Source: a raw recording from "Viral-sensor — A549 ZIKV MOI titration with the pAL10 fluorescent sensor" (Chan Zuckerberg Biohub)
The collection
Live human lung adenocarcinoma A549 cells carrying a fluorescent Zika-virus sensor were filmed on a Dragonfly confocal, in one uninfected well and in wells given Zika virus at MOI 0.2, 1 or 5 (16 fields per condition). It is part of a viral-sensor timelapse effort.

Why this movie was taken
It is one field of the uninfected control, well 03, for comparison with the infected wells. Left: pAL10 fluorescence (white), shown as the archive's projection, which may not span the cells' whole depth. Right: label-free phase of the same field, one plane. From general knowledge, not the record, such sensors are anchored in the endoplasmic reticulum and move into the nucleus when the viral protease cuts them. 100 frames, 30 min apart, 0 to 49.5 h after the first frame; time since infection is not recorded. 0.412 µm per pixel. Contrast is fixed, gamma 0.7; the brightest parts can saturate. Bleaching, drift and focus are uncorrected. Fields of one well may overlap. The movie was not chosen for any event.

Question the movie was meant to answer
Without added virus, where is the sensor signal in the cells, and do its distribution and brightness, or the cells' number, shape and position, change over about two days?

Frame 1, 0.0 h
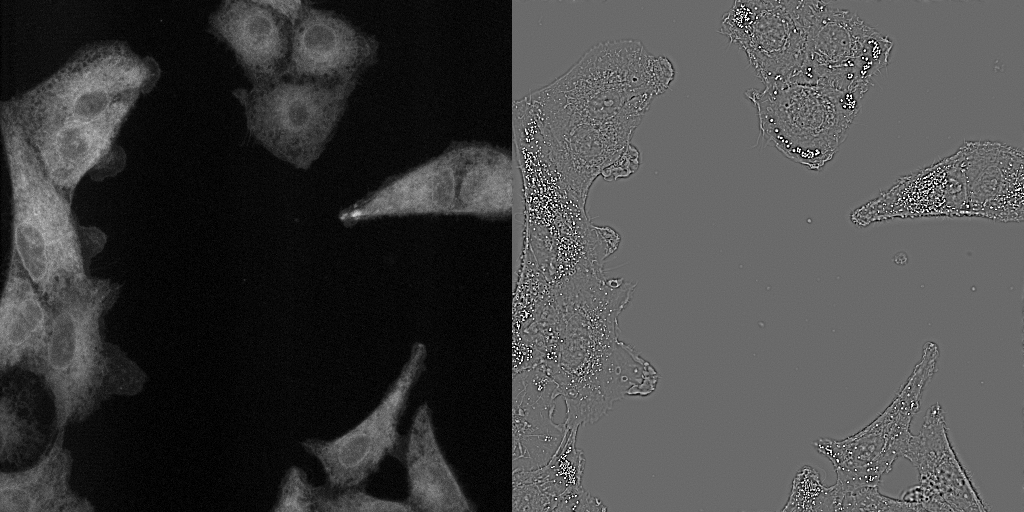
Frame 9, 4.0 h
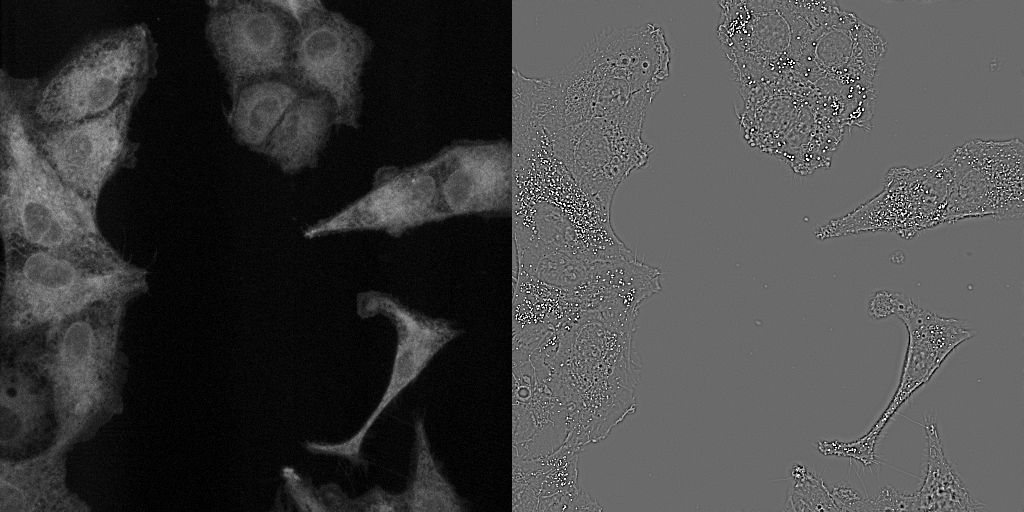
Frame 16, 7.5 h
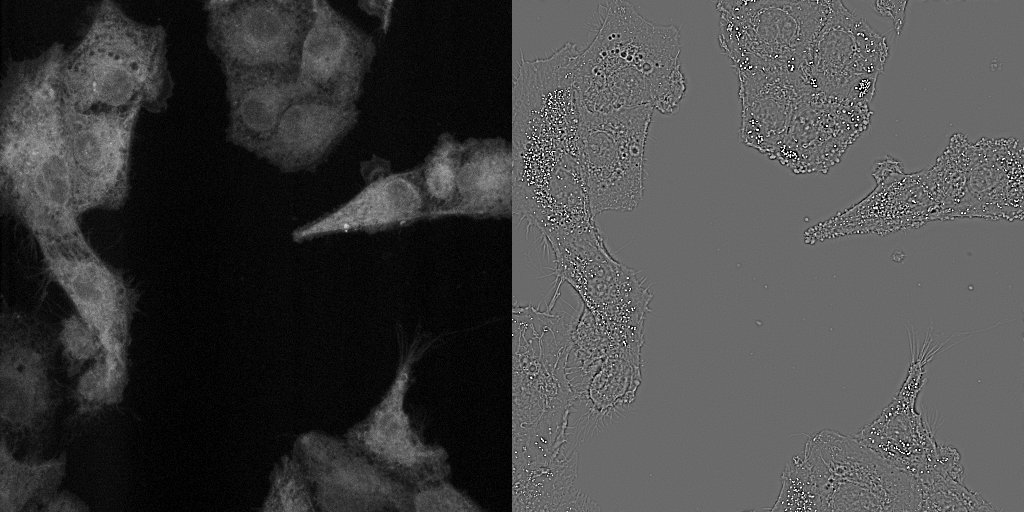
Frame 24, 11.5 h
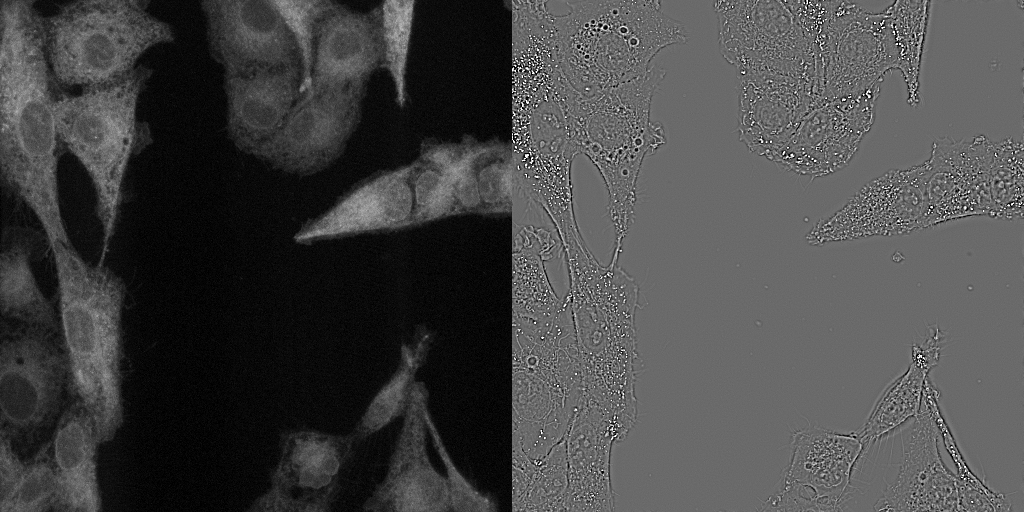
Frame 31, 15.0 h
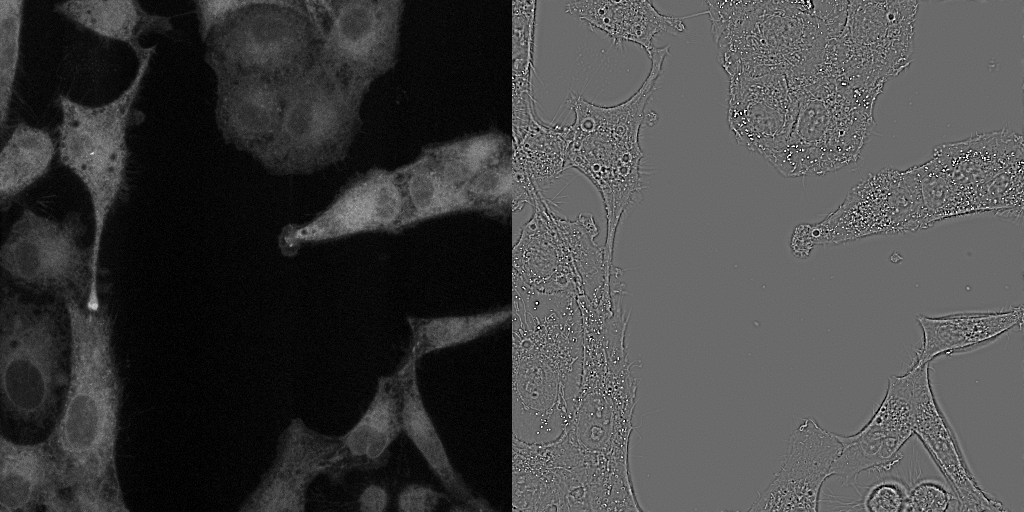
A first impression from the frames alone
Weak expresser with a large nucleus, apparently undivided for about 28 h, precedes the five-hour rounded cell and the two-nucleus territory. Seen: a dim cell with a conspicuously large nucleus can be found at this margin in the sampled frames from the start to 28.5 h. It then retracts, and a faint round cell sits there from 29.5 to 33.5 h, blebs heavily at 34.0-34.5 h and flattens. Two rimmed nuclei with no clear boundary lie there from 36.5 h. Inference: these are successive states of one cell, perhaps large or polyploid with a long interphase, then a delayed mitosis and possibly failed cytokinesis. The notes treat the rounding alone; the long interphase and large nucleus beforehand could explain it. Identity across the retraction at 29 h is not certain, and the cell is cut by the field edge.

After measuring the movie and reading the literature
Large-nucleus cell rounds five hours, becomes two-nucleated
In an uninfected culture, one lung-cancer cell with an unusually large nucleus did not divide for at least 28 hours, stayed rounded for about five hours as if dividing, and then flattened as what is probably one cell with two nuclei; one other cell in the same well looked similar, but why this happens was not tested.

What cannot be tested here comes first: there is no chromatin or membrane marker, frames are 30 min apart, and part of the cell lies beyond the field edge with no overlapping field found. Ploidy, furrow regression and the cause of the delay therefore stay open.

The first reader linked three glimpses at the left margin of an uninfected field: a dim cell with a large nucleus, a long-lived round cell, and a territory with two nuclei. Inspection of every frame to 60 supports one identity. The cell is present throughout frames 1-58, and nothing rounds or divides there for 28.5 h. At 29.0 h its nucleus loses its rim and it retracts; at 29.5 h a round cell occupies the spot among retraction fibres. That is very likely mitotic entry.

The mitosis is slow. Six ordinary mitoses seen to yield two cells, in this field and two others of the well, were round for about 0.5-1.5 h. This cell stays round to 33.5 h, blebs and looks notched at 34.0-34.5 h, and spreads. From 36.5 h two rimmed nuclei lie together, with no border visible for the 7.5 h both are fully in field. I put a truly binucleate outcome at about 80%. A hidden sister border is the main rival: projection and dim signal could conceal one, and I compared border visibility with only one ordinary division.

The nucleus was large: median 262 µm² against 138 µm² for twelve neighbours measured later. Its products were about 142 µm² each at frame 84, but 112-155 µm² across frames. Area would halve in any division, so this is not evidence of polyploidy. One neighbour traced at 233 µm² and another, unreliably, at 194 µm², so large nuclei may not be rare. 'Long' interphase is weak, since birth was not seen.

A second cell, in field 002001, had a 215-227 µm² nucleus, stayed round about 4 h, blebbed, and flattened with two touching nuclei. That makes two cells, in 2 of 5 uninfected fields, all one well. It is not a rate: my detector missed the index cell's round phase and several flagged edge events were not resolved. The MOI 1 field was uninformative.

The record mentions none of this. The nearest paper opened, PMC9957731, reports lengthening M phase and karyokinesis without cytokinesis in polyploid giant cancer cells; PMC5438690 reports binucleate cells in ordinary cultures of other lines. The event is real and of a known kind. Whether nuclear size predicts it is untested: two slow cells against three usable traces of briefly rounding ones.

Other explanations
1) Two sister cells whose border is not visible (about 15%). Projection and dim signal could hide it, and phase is one plane. Against: in one ordinary division the border is plain within frames 5-10, and here both nuclei lie behind one smooth edge. I did not score border visibility in the other divisions, so the comparison is 1 division.
2) Mitotic slippage with two nuclear masses rather than anaphase plus failed cytokinesis (about 20% as mechanism; still binucleate). Against: two similar, smooth, separate nuclei and a two-lobed stage at frames 69-70.
3) Another product beyond the left edge, as in a multipolar division (about 10%). The round cell is edge-cut in frames 61-69, and no overlapping field exists among those opened.
4) The round cell came from elsewhere (<3%): checks.
5) Dying cell (<2%): it re-spread with rimmed nuclei.
6) Phototoxicity or sensor stress as cause of delay: untested; 6 ordinary mitoses under the same illumination show only that it is not sufficient.
7) Display artefact: projection can superimpose cells, and edge-cropping hides part of the cell; either could produce the 'two nuclei in one cell' appearance or hide a sister. Neither could produce the round phase cell or the rim loss. No frames were averaged over time.

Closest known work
Nearest: PMC9957731 (passages opened), polyploid giant cancer cells: endomitosis lengthens from 2.0 h to as much as 7 h over successive rounds, with karyokinesis without cytokinesis. Same: longer M phase together with binucleation. Differs: ovarian-carcinoma cells with membrane and H2B markers over several rounds.
PMC5438690 (passages opened): binucleate cells by failed cytokinesis in spheroids, with lower levels in ordinary 2D cultures of TSA/pc, Hek293 and HeLa. Same outcome; other lines.
PMC4910772 (passages opened): nanotube-induced binucleation in MDA-435; 0 of 232 untreated cells. Differs: induced.
PMC6199859 (passages opened): staurosporine-induced polyploid A549; polynucleated giant cells in treated but not untreated cultures. Same line, but drug-induced.
PMC11090133 (abstract only): hepatocytes become binucleate by late regression with normal mitotic timing. PMC13672370 (abstract only): slippage, not cytokinesis failure, gives deformed nuclei.
What is left as new: only the instance, two untreated sensor-carrying A549 cells in one well. No paper found describes this dataset; the searches were few and covered titles and abstracts.

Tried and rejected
Search for overlapping fields to recover the off-field part: no consistent overlap. Automatic round-cell detector: at low threshold mostly false hits; stricter it found ordinary mitoses and the second case but missed the index cell's round phase, so it fails as a census and its durations were not used; round times were read from image strips. First backward nuclear tracking ran to the cell edge (median 492 µm²), replaced by seeded tracing. Traces that visibly missed the nucleus were not used, including the second cell's later nuclei (87 and 111 µm²) and two ordinary dividers (72 and 235 µm²). Dropped from my first draft: 'no second case elsewhere' in three fields; border-free for 11 h (now 7.5 h fully in field); and the claim that the nuclear sum matches the parent.

